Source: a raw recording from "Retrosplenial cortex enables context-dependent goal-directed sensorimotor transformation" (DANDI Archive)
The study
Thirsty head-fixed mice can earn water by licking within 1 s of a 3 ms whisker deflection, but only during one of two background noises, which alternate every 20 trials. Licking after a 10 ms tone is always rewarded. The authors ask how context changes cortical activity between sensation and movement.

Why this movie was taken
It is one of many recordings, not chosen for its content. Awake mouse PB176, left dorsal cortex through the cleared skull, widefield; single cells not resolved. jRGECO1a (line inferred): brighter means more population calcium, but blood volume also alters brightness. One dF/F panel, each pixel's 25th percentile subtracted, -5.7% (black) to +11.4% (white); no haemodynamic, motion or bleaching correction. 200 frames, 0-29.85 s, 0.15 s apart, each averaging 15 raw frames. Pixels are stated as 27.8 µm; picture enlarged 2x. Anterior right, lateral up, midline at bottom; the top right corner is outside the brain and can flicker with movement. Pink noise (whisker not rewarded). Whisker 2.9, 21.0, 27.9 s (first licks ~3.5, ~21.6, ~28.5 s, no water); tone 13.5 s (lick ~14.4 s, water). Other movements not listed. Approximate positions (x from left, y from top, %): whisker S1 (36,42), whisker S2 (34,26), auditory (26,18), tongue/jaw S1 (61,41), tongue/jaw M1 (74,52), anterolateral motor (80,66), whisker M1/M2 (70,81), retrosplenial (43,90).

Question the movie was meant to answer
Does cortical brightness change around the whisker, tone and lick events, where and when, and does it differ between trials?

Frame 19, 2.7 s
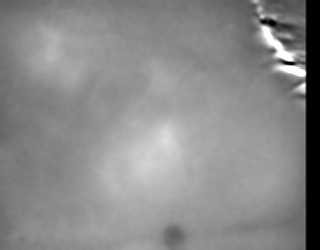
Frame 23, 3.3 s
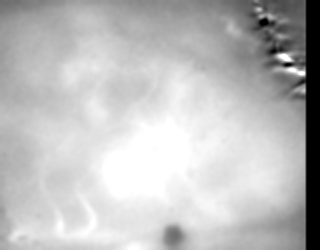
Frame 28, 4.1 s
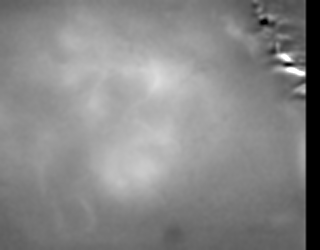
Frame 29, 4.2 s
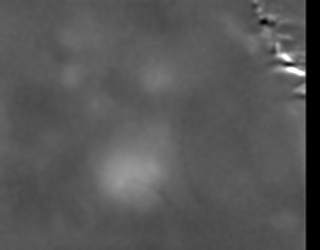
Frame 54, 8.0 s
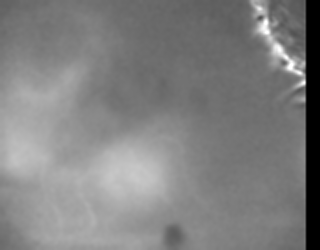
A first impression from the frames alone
Whisker S1 forms a spared island in the hemisphere-wide surges. Seen: an oval in whisker S1 stays darker than a brighter ring around it at 2.7, 3.3, 13.7, 14.4, 28.2 and 28.9 s, and again in quieter activity at 25.8 s. Around the rewarded lick the same oval is where the post-lick trough begins (14.4, 15.2, 15.5 s). The compact focus after deflections (28.1, 28.2 s) sits at its posterior rim. Inference: barrel cortex may be actively left out of the movement and arousal surge, for example by surround or feedforward inhibition or because whiskers are held still. Alternatively it has the fastest or largest local blood inflow, which would hide firing there. The notes treat the trough but not this repeated spared island. If neural, a quieter barrel field during movement would matter for detecting the whisker cue.

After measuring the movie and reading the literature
Whisker cortex brightens less in activity surges
In 18 of 19 bursts of cortex-wide activity in three mice that licked, a patch in the whisker-touch area brightened less than its surroundings, though it still brightened in 18 of the 19 and only 8 times was fully ringed by brighter tissue.

What cannot be tested comes first. There is no haemodynamic correction, whisker or body tracking, or barrel map here, so cause and mechanism are open. Two of the first reader's claims fail: the patch is not left out, and the 25.8 s example is a different spot.

What is seen is a patch at the lateral-anterior side of whisker S1 that brightens less than its surround when the hemisphere brightens. With one fixed site, this happened in 7 of 7 surges of the main movie, 3 of 3 in another session of the mouse, 3 of 3 in PB187 and 5 of 6 in PB173: 18 of 19 in three licking mice. PB175, which gave no lick responses, showed 5 of 7 and a small mean; the tdTomato control 2 of 4 and none on average. The patch still rose in 25 of 26 calcium surges, and all eight surrounding sectors rose more in only 8. One surge, in PB173, was reversed. So the effect is a lower gain with a ragged ring. It is also not the only low-gain patch in the hemisphere.

Could processing make it? Subtracting a fixed 25th percentile cannot create a change in time. Averaging 15 frames and 0.8 px smoothing blur timing to about 0.15 s and space to about a pixel, far smaller than the oval. Dividing by a local baseline could scale one region down, but then quiet fluctuations would shrink too; they match neighbouring patches. The excerpt matters more: 30 s per movie and 26 calcium surges, with the site picked in the main movie. The three licking replications, ranking 2, 17 and 10 of 384, are the fairer test. Blood and scattered light remain.

The contrast flips within about one frame, at 2.7 s before the stimulus, faster than a local blood response is expected to be. Evoked whisker spots lie at the patch's posterior-medial side, which suggests anterior barrel field. I therefore favour, at about 55%, weaker recruitment of that field than of limb, orofacial and S2 cortex. My first idea, that it loses unusually large quiet fluctuations, did not survive the test. Inhibition and still whiskers are untested.

The source paper's passages that I read do not report it. The nearest result is Shimaoka et al., where running hyperpolarises barrel cortex while limb cortex depolarises. Against simple suppression, excitatory barrel cells depolarise at whisking onset. New is only the relative calcium deficit of an anterior patch during surges in licking mice.

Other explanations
1. Gap effect (about 20% as the whole story): the site merely lies between separately active S2, orofacial and limb foci. For: full ring in only 8 of 26 calcium surges, uneven ring, ordinary quiet variability, PB173 reversal. Against: it recurs at one site, rank 1, 2, 17 and 10. It overlaps the main explanation, since both mean less surge drive.
2. Blood volume (about 20% as main cause). For: no correction; vessels stand out in troughs; darkening after the rewarded lick is first visible in the same oval. Against: deficit appears within a frame and there is no island in tdTomato; that control has only 4 smaller surges, so it is weak.
3. End of an earlier spontaneous barrel event (about 3% as sole cause). For: at 21.0 s the site was +1.2 and simply fell to about 0. Against: at 13.65 and 28.2 s it started at or below its ring and still went more negative.
4. Opacity, vessel, display, averaging or baseline (about 2%). Against: see processing check in the full report.
Surround or feedforward inhibition, held-still whiskers: possible mechanisms, none tested.

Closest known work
Nearest: PMC5883328 (Shimaoka 2018; passages opened). Widefield voltage imaging: running and pupil dilation go with hyperpolarised barrel cortex and depolarised limb cortex; haemodynamic signals were spatially uniform. Same: barrel cortex is the exception among activated neighbours. Differs: running, voltage, absolute decrease. Left as new: a relative calcium deficit, in an anterior patch beside the stimulated whisker's spot, in surges of head-fixed licking mice.
PMC8285666 (Esmaeili 2021; passages opened): RCaMP widefield, related task. Transient decrease in orofacial cortex after the whisker stimulus, then a widespread rise; tdTomato changes much smaller. Differs: the suppressed area is tongue/jaw cortex.
PMC10263341 (passages opened): single barrel cortex cells; at whisking onset excitatory cells depolarise but firing changes little (0.2±2.9 Hz), PV and VIP cells fire more. Differs: no map, no licking. The depolarisation argues against simple suppression.
PMC6565743 (search abstract only): barrel cortex activity increases in running with whisking, so published signs disagree.

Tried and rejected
- Larger quiet-state fluctuations in the patch as the explanation: not supported; sd is ordinary for its neighbourhood.
- 'Left out' or 'spared': rejected; the patch rises in 25 of 26 calcium surges.
- 'Always ringed': rejected; 8 of 26.
- 'Unique in the hemisphere': rejected. In the same mouse's other session, closed minima of similar depth lie in medial frontal and posterior-medial cortex.
- 'Also at 25.8 s': not the same oval.
- Slope on the global signal: the site is a minimum in the main movie but shallow, 0.10 below its ring; weak in PB175.
- Lagged correlations of contrast change with global rise: only -0.07 to -0.36 in licking movies, about 0 or positive in PB175.
- Frame-to-frame regression with a per-movie optimised centre gave nominal effects in tdTomato too (-0.083), so it was dropped as circular; the fixed-site tests are used.
- Single-frame global jumps with optimised centres: several show no deficit, for example f189 in the main movie and f128-129 in PB173.
- High-minus-mid contrast is also significant in PB175 (-0.39, p=0.011) without an enclosed island, so part of the effect is not specific to an oval or to licking.

